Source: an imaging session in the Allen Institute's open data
# Noradrenaline axons in motor cortex pulse about every two seconds

The noradrenaline axons in this mouse's motor cortex were seldom quiet for long. They brightened together, dimmed, and brightened again about every two seconds, often as the animal moved. The start of a trial triggered a pulse and then a pause. The lick that collected water usually came near the top of a pulse, and about half of the recorded cortical neurons rose and fell with the axons. Five and a half minutes into the task the axons climbed to a higher level and drinking faltered. The pulses briefly quickened, and later became irregular.

This was the animal's first day on a task meant to teach it to control one neuron. There is only a hint that it learned. The session instead shows how a brainstem arousal signal and a patch of cortex behave as a novice collects easy rewards and then stops collecting them promptly. All measurements come from nine minutes in one mouse.

## The system and the experiment

The locus coeruleus is a small brainstem nucleus that supplies the cortex with noradrenaline. Other work shows that its neurons fire briefly after salient events and around the start of actions, and that their sustained firing follows arousal (reviewed by Breton-Provencher, Drummond and Sur, 2021). Their cortical axons share a common signal across millimetres and respond even to whisker twitches (Collins and colleagues, 2023).

Here the axons and their potential targets were watched together. In a five-month-old female mouse, noradrenaline neurons of the locus coeruleus carried a green calcium sensor directed to their axons, jGCaMP8s. Cortical neurons, presumably mostly excitatory, carried a red one, jRGECO1a. A two-photon microscope imaged a square 0.56 mm wide, 150 µm down in upper layer 2/3 of primary motor cortex, 19 times a second.

The field gave 125 neurons, found by their activity, and 158 small patches lying on axons. Single patches were faint, so the axon signal described here is pooled, and its changes are percentages of its mean brightness. It reports calcium in the axons, which is only a proxy for transmitter release. Fluorescent specks in the same tissue, presumed inert, show what movement and optics alone can do.

Each trial began with a water spout pulling away, followed by a tone. The brightness of one chosen neuron then drove the spout back in nine steps, typically over four seconds. Once the spout had arrived, a lick released water. All 51 completed trials were rewarded. Licks were recorded only on contact, and not during the last second before each trial.

## 1. The axons pulse as one, about every two seconds

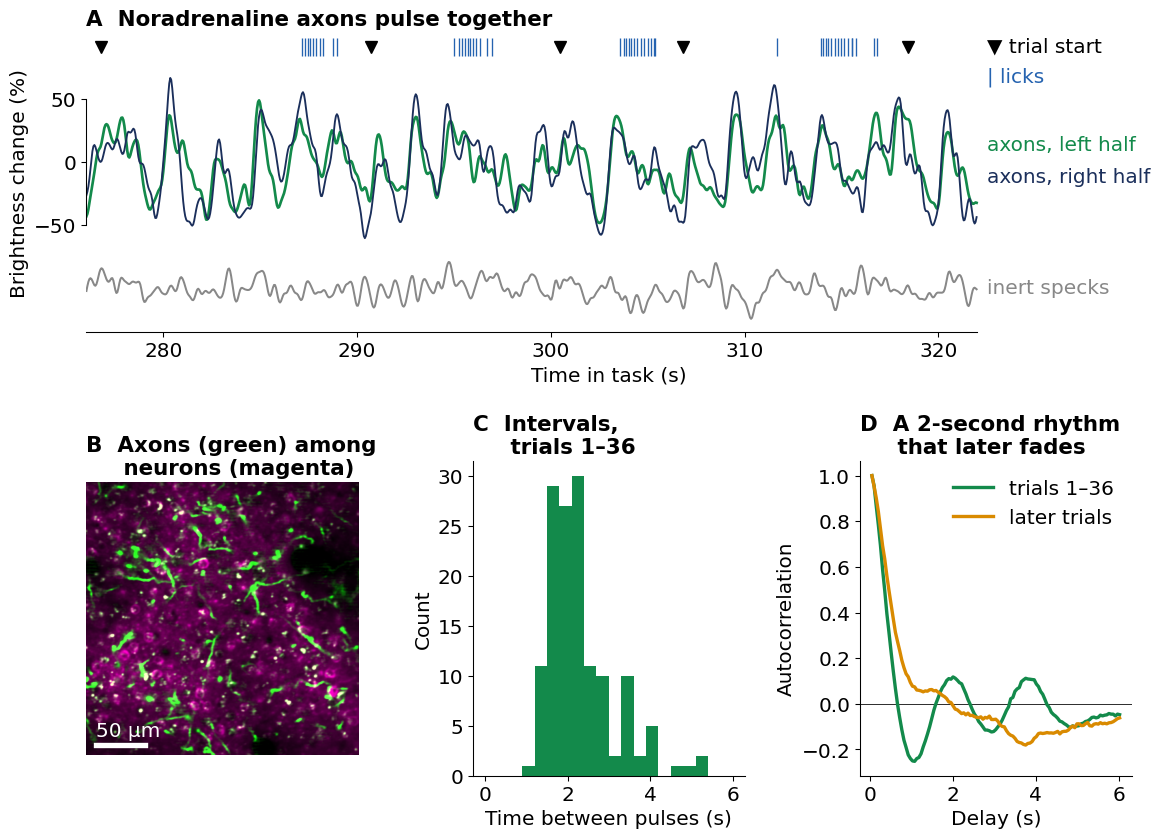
The axons produced 228 pulses, about 25 a minute. A typical pulse lasted 0.9 s at half height and rose about 40% from trough to peak. The inert specks changed by about 2% at the same moments, so tissue sliding through the focus is a poor explanation.

The whole field took part. Of the 158 patches, 139 significantly followed the axons lying more than 100 µm away, and none ran against them. The left and right halves of the field correlated at 0.78 (panel A), or about 0.98 after allowing for measurement noise. At this resolution the cortical patch receives a single noradrenaline signal. The branches could belong to only a few parent neurons, so this need not mean that the whole nucleus fires in unison.

During the first 36 trials the median interval between pulses was 2.1 s, and half of the intervals lay between 1.7 and 2.6 s (panel C). The signal tended to be opposite to itself 1.1 s later (correlation −0.23) and similar to itself at 2 s (+0.11) and again near 4 s (panel D). None of 1,000 simulated signals without a rhythm came close to this swing, though the stretch was chosen after the fact and the whole session's swing was less than half as large. It is a loose rhythm that loses its phase within a few cycles.

The task did not simply impose it. Eighty-two pulses occurred away from any trial start or recorded lick. A little over half of the swing, mainly the dip after each pulse, remained once the average responses to task events were discounted. When the spout was made slower, the interval barely changed, from 2.1 to 2.2 s.

The pulses were, however, tied to the body. Displacements of the brain, mostly under a micrometre and a rough sign that the mouse was moving, predicted 43% of the variance in the axon signal. Task events predicted 20%. Many apparently spontaneous pulses probably accompanied unrecorded movements of the jaw or face, although the displacements showed no two-second rhythm of their own.

One possible ingredient is self-inhibition. Locus coeruleus neurons are known to inhibit themselves through α2 noradrenaline receptors, and in a model this inhibition outlasts a burst (Baral and colleagues, 2022). Steady drive combined with such a pause could produce repeated pulses. The rhythm could also be inherited from elsewhere. In rats performing a maze task, most locus coeruleus neurons locked to a cortical and hippocampal rhythm near 0.4 Hz that aligned to task events (Xiang and colleagues, 2023), close to the 0.5 Hz seen here.

## 2. A pulse marks the start of licking

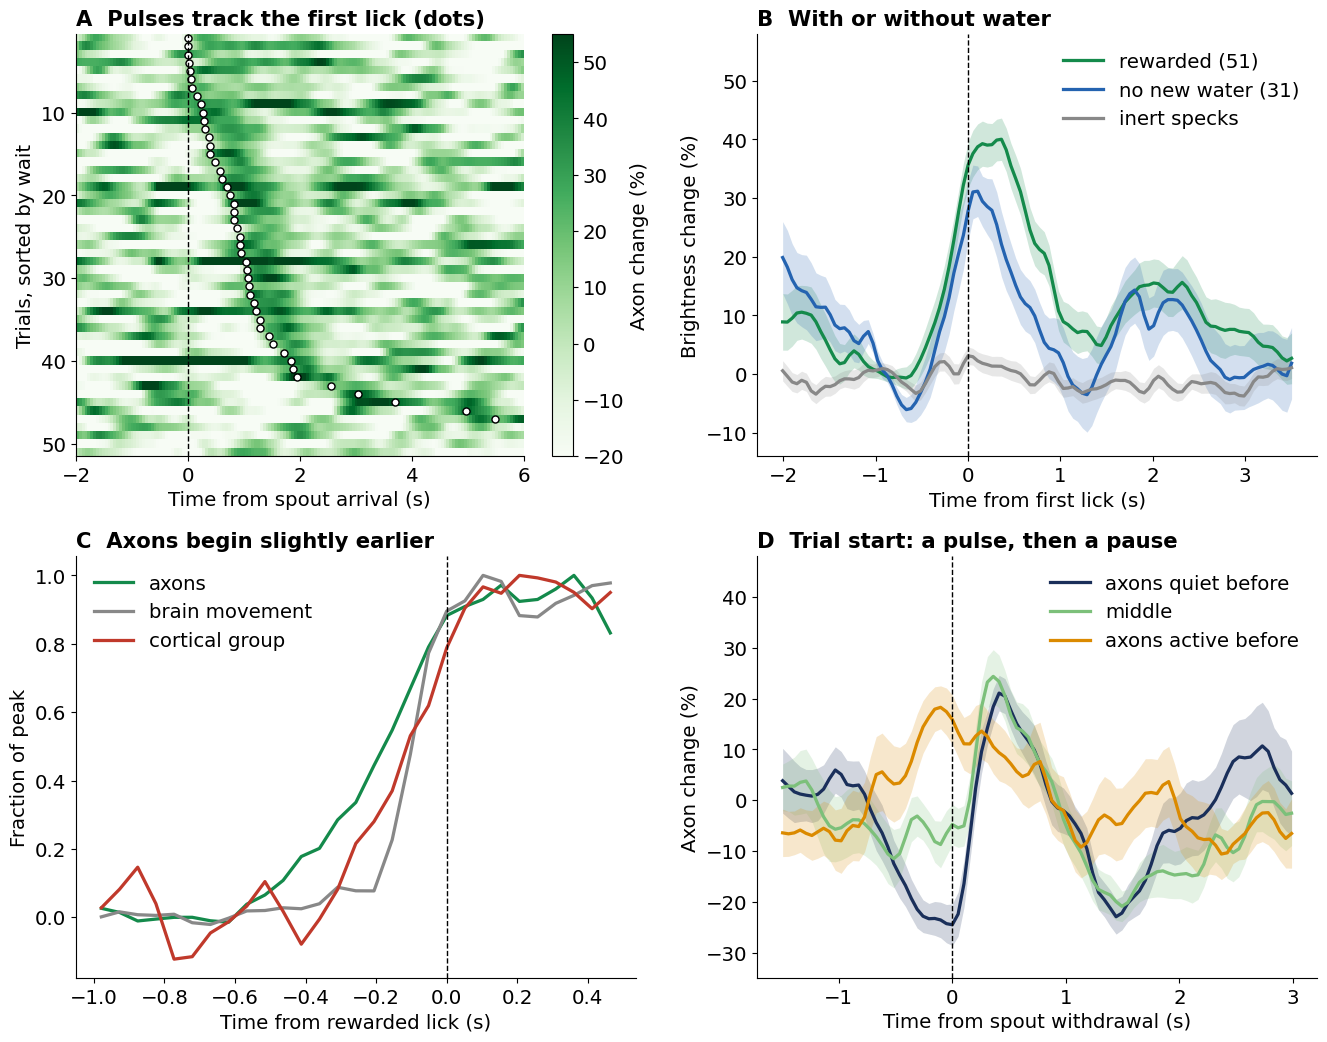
The axons brightened by 39% around the lick that released water. A pulse peaked within half a second of that lick on 42 of 51 trials, where chance would give 21. When the mouse was slow to lick, the pulse was late too (panel A). On the 14 trials with a wait longer than 1.5 s, the spout's arrival produced no rise (−5 ± 6%, mean and standard error), while the eventual lick brought the usual 38%.

Water cannot have triggered the pulse, because the rise began about 0.35 s before the tongue touched the spout. It peaked about 0.2 s after contact. The axons also began to rise about 0.17 s before the brain began to shift (95% interval 0.04 to 0.32 s). By half height that lead was under 0.1 s (panel C), so on average the axons build gradually just ahead of an abrupt movement.

Thirty-one lick bouts that released no new water came with a pulse as well, of 27% (panel B). Rewarded pulses were larger and lasted longer. That may reflect reward or simply vigour, since rewarded bouts held about seven licks in their first second and the others two. The axons did not follow licking as such. One second into drinking they were back at their session average while the tongue was still making about five licks a second.

The probable source is an input to the locus coeruleus from circuits that launch an action, which fits the firing before movements seen in other work.

## 3. The start of a trial triggers a pulse and a pause

The start of a trial raised the axon signal by 21% within about a quarter of a second. A pause followed. Between 1.2 and 1.7 s the axons sat 13% below their average, and they were below average on 42 of 51 trials. The next pulse typically came 2.3 s after the triggered one, but too variably to leave a second peak in the average. Any reset of the rhythm therefore held for one cycle at most.

The response depended on what the axons had just been doing (panel D above). Trials split into thirds by the preceding activity began at −23%, −5% and +14%. They reached similar levels: +16%, +21% and +11%. Measured against the course the signal would normally have taken, the trial start added 27 percentage points when the axons had been quiet and only 8 when they had been active.

This is what a population would do if recently active cells were hard to recruit again. Saturation of the sensor is unlikely, because licking drove the same axons higher. The pause gives mixed support to self-inhibition. It was 18% deep in the two thirds that responded strongly and only 3% in the remaining third, yet from trial to trial its depth did not follow the size of the response (correlation 0.09). A separate inhibitory input could contribute, as could the mouse holding still.

Few cortical cell bodies registered this event. Only 2 of the 125 neurons responded reliably, one of them on 45 of 51 trials, although weak responses would be missed in such noisy cells.

## 4. A scattered half of the neurons follows the pulses

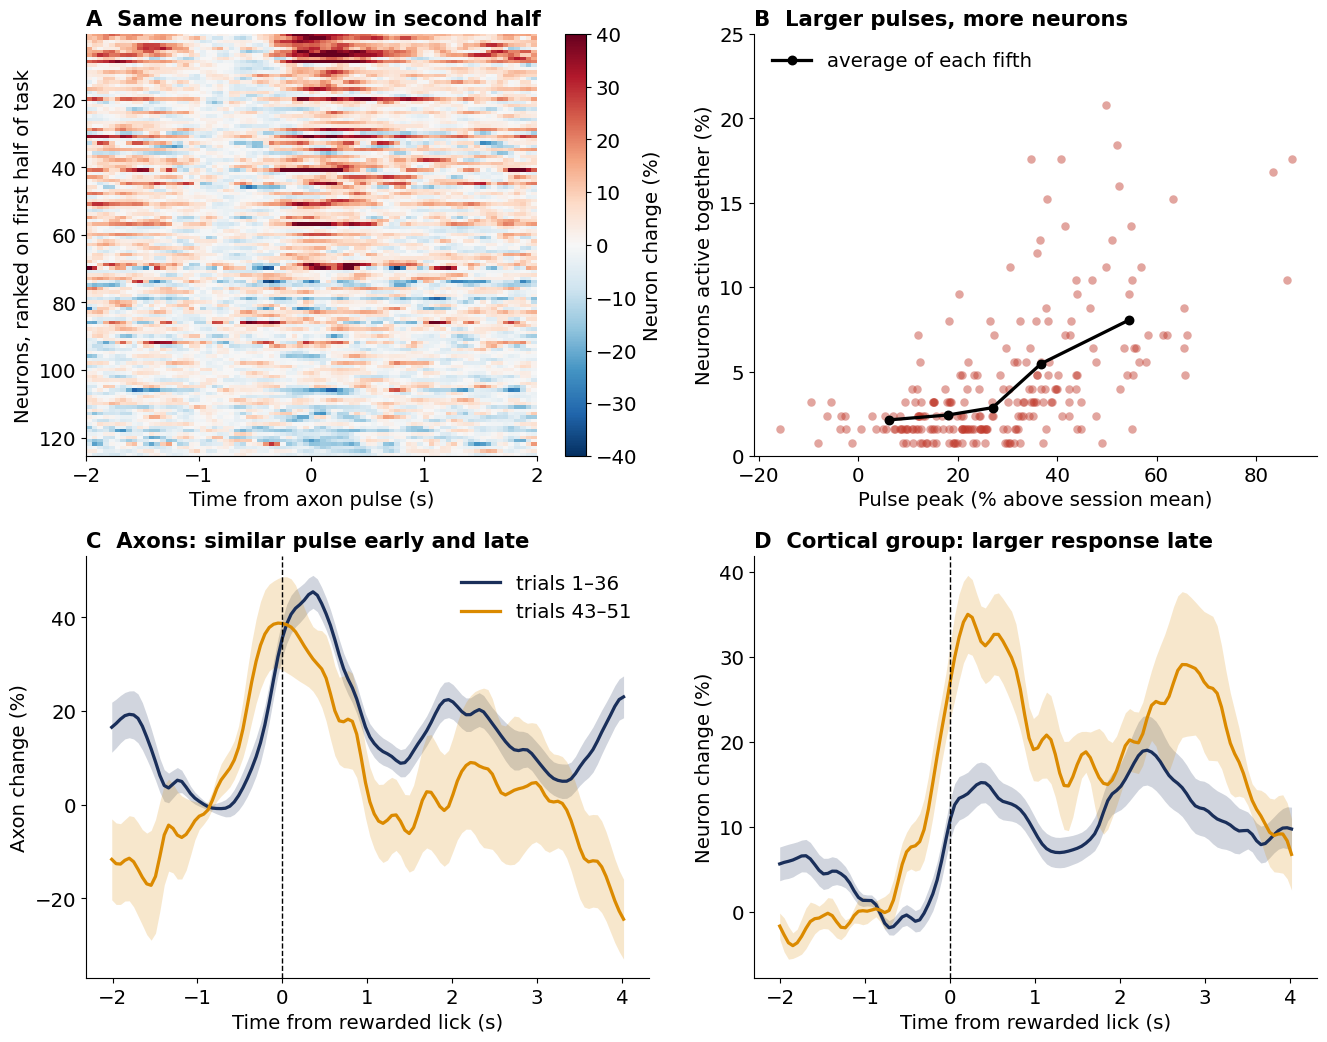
Sixty-eight of the 125 neurons (54%) rose and fell significantly with the axons after the glow of surrounding tissue was fully discounted. Fifteen did the opposite, or ten with a milder discount. Each neuron was a weak follower, with a median correlation of 0.15, and about one speck in seven passed the same test, so movement may account for some of the weakest. The group's average correlated with the axons at 0.57 and trailed them by about 0.1 s, a delay that the two different sensors could account for.

Membership was stable. A neuron's coupling in the first half of the task predicted its coupling in the second (correlation 0.73; panel A shows the second half). The strongest pattern shared among the neurons, found without reference to the axons, involved essentially the same cells, although it carried only 6% of their noisy variance. The followers formed no spatial cluster. Neurons within 50 µm of each other were no more alike than neurons over 400 µm apart, with a mean correlation of 0.02 in both cases. The remaining neurons had weaker signals, so some may be undetected followers.

Small pulses passed with little cortical activity. During the smallest fifth, 2% of neurons were clearly active at once, no more than between pulses. During the largest fifth, 8% were (panel B). On 14 occasions between 12% and 22% of the neurons were active together, more than independent cells would produce. Twelve of these events fell within 0.6 s of a pulse peak, where chance would give seven.

The best explanation is a shared drive related to movement and arousal that reaches both the brainstem and these neurons. Fifty-two neurons stayed coupled after licking and brain displacement were accounted for, but those are crude measures of what the body did. The trial start raised the group by only 3 ± 2%, about half of what an equal rise in the axons brought at other times. That leans towards a shared drive, but does not exclude an effect of noradrenaline itself.

## 5. The cortex rises again two seconds after a reward

The cortical group rose twice after each reward on average (panel D above). In the first 36 trials it rose by 14% with the first lick, sagged to 7% while licking continued, and climbed to 17% a little after two seconds. Over the whole session, 13 neurons were significantly excited at the start of drinking and 16 about two to three seconds later. Seven of the 14 large population events fell in that later window, which was chosen after the fact but covers only 9% of the session.

Drinking bouts typically lasted 1.7 s, yet the second rise was not locked to their end. The group changed by only 1 ± 1% across the last lick of a bout. The timing of its second peak followed the axons' next peak (correlation 0.53) better than the end of the bout (0.10), and on 30 of 51 trials the mouse was still licking, or licking again, in that window.

The axons' second peak was about half the height of their first (panel C above), whereas in the first 36 trials the cortex's second peak was at least as high as its first. A plausible guess is that an unmeasured movement, such as a shift of posture or forelimb, often follows drinking and recruits these neurons strongly.

## 6. The axons surged as drinking faltered

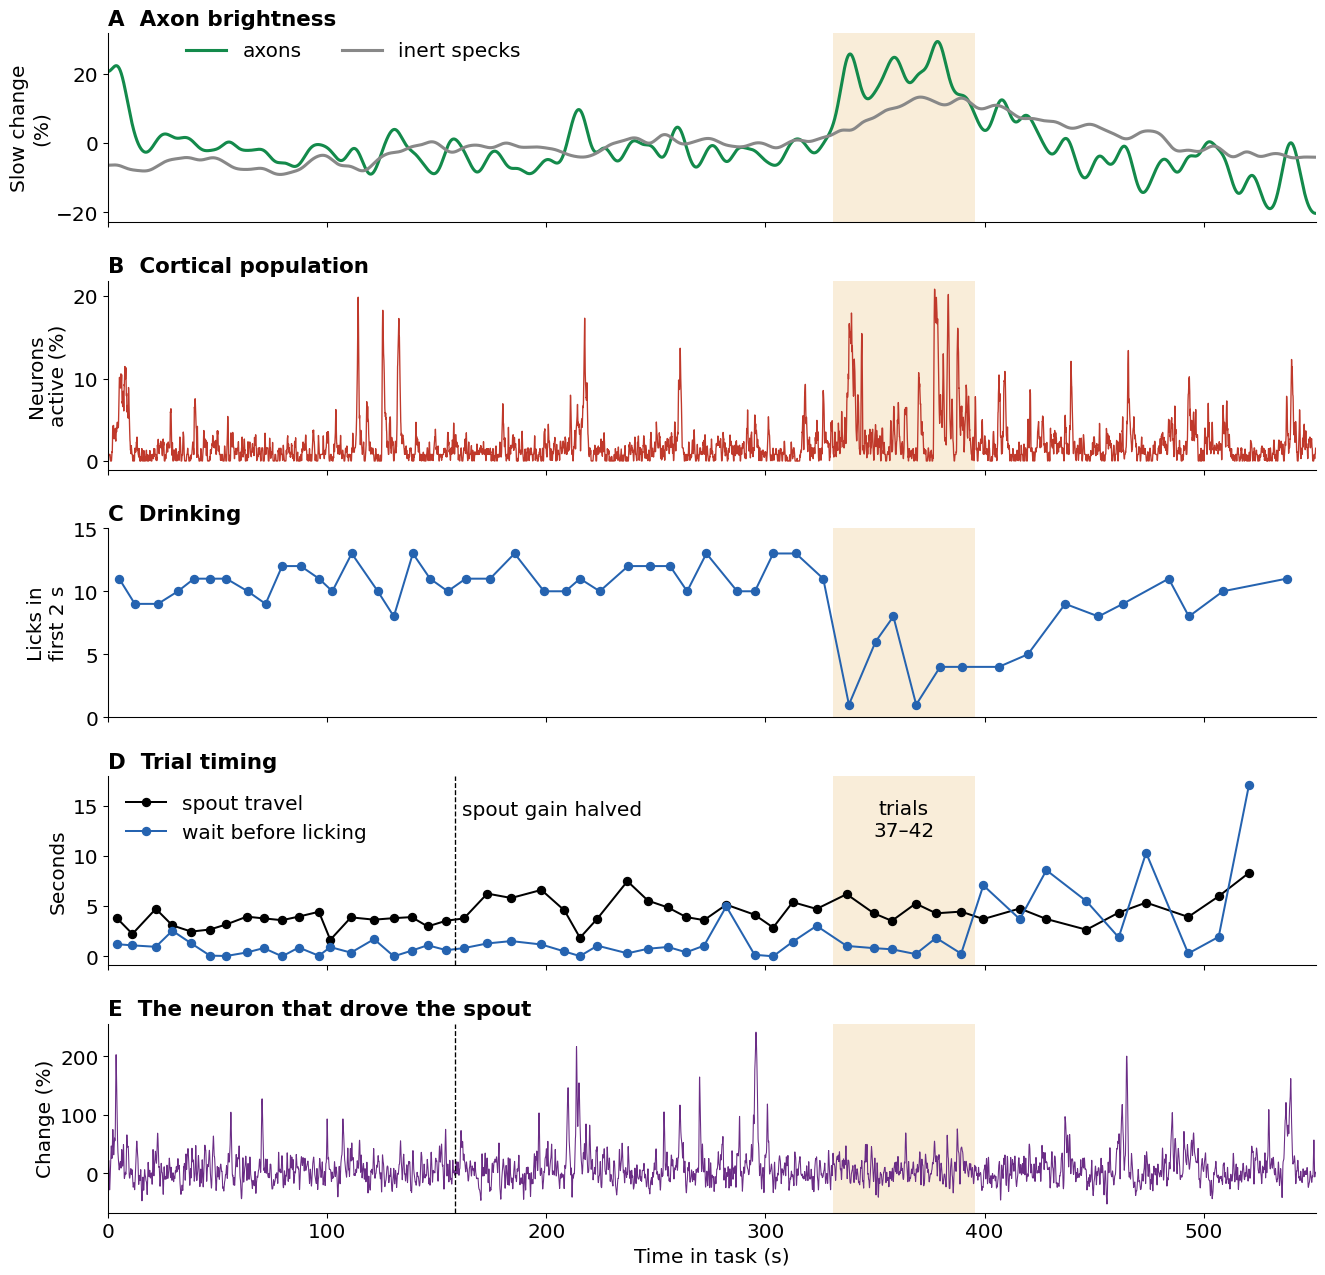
The experimenter noted that the mouse seemed sated by about trial 40. Satiety might be expected to lower arousal gradually. Instead the axons abruptly became more active.

For 36 trials the mouse made about 11 licks in the first two seconds of each reward. On trial 37 it made one, and across trials 37 to 42 its median was four, although it still touched the spout promptly. During those 65 s the axons were 22% brighter than in the preceding 16 trials. They kept pulsing, and for the first 30 s the pulses came every 1.5 s, faster than in any earlier half minute. The share of neurons active at any moment rose from 1.8% to 4.1%, and six of the 14 large population events occurred.

About half of the axons' brightening was probably optical, because the inert specks also brightened, by about 10%. The specks rose over tens of seconds, whereas the axons jumped at the outset (panel A). A shift in focus or a narrowing of blood vessels could explain the slow part. The remaining 10% or so is the safer estimate of increased axon activity.

The session's three largest axon peaks all fell in this stretch, and they coincided with its three most violent bouts of brain movement. Grooming or struggling could therefore have caused both the surge and the poor drinking.

The surge then subsided and left a different state. In the last nine trials the mouse waited a median of 5.5 s before licking, against 0.85 s in the first 36, although its drinking recovered to about nine licks in two seconds. Pulses came every 2.5 s, without a clear rhythm. Seventeen of them passed with the spout in reach and no lick, so a pulse does not compel the action. When the mouse did lick, the axon pulse was about as large as before (35% against 43%), but the cortical group responded more than twice as strongly (33% against 14%). Starting to drink from rest may have required a larger movement. A bigger drop of water from trial 46 did not restore prompt licking.

The sequence only partly resembles the adaptive gain theory of Aston-Jones and Cohen (2005), in which brief bursts accompany engagement and sustained firing accompanies leaving a task. By the time the mouse was slowest to respond, the axons were back at their earlier level. They were also high on the very first trial, when it drank normally. The surge is a single episode, and its boundaries were drawn after the fact.

## 7. The chosen neuron's transients contributed little to its success

In experiments with this task, mice can learn within minutes to raise the activity of the chosen neuron more than that of its neighbours (Daie and colleagues, 2026 preprint). Here the perfect success rate says little about learning. The neuron gave only 22 clear calcium transients (panel E above), and on 41 of 51 trials the spout completed its journey without one. The threshold for moving the spout lay below the neuron's usual brightness and was exceeded two-thirds of the time. About 90% of the drive came from baseline fluorescence and its flicker, which may include spikes too small to resolve.

Around trial 20 the spout's gain was roughly halved. Travel time rose from 3.7 s to about 6 s for three trials and then settled near 4.4 s. Transients became about twice as frequent for a while, with 11 in trials 21 to 36 against 5 in a similar span before. In those trials the neuron was 13% brighter during spout travel than before the change, a rise that ranked 12th of 125. That hints at an adjustment, and the experimenter also noted some learning. But travel time showed no reliable trend after the change, and over all the later trials the neuron's 9% rise was ordinary, ranking 51st.

The neuron did belong to the group that followed the axons, with a correlation of 0.22. Its transients were hardly needed for reward, which probably left little pressure to single it out.

## What this suggests

In this mouse, noradrenaline input to motor cortex was a shared train of pulses, responsive to outside events and aligned with the start of actions. The pulse at each reward began before the water came, so its onset was better placed to signal that the animal was acting than that it had succeeded.

If noradrenaline helps to open windows for plasticity, those windows would here recur every two seconds and coincide with activity in the same broad group of neurons. One guess is that early training would then tend to reinforce a whole-body action before it could isolate one cell. Testing that would take a harder task, more days, and a way to shift the pulses in time.

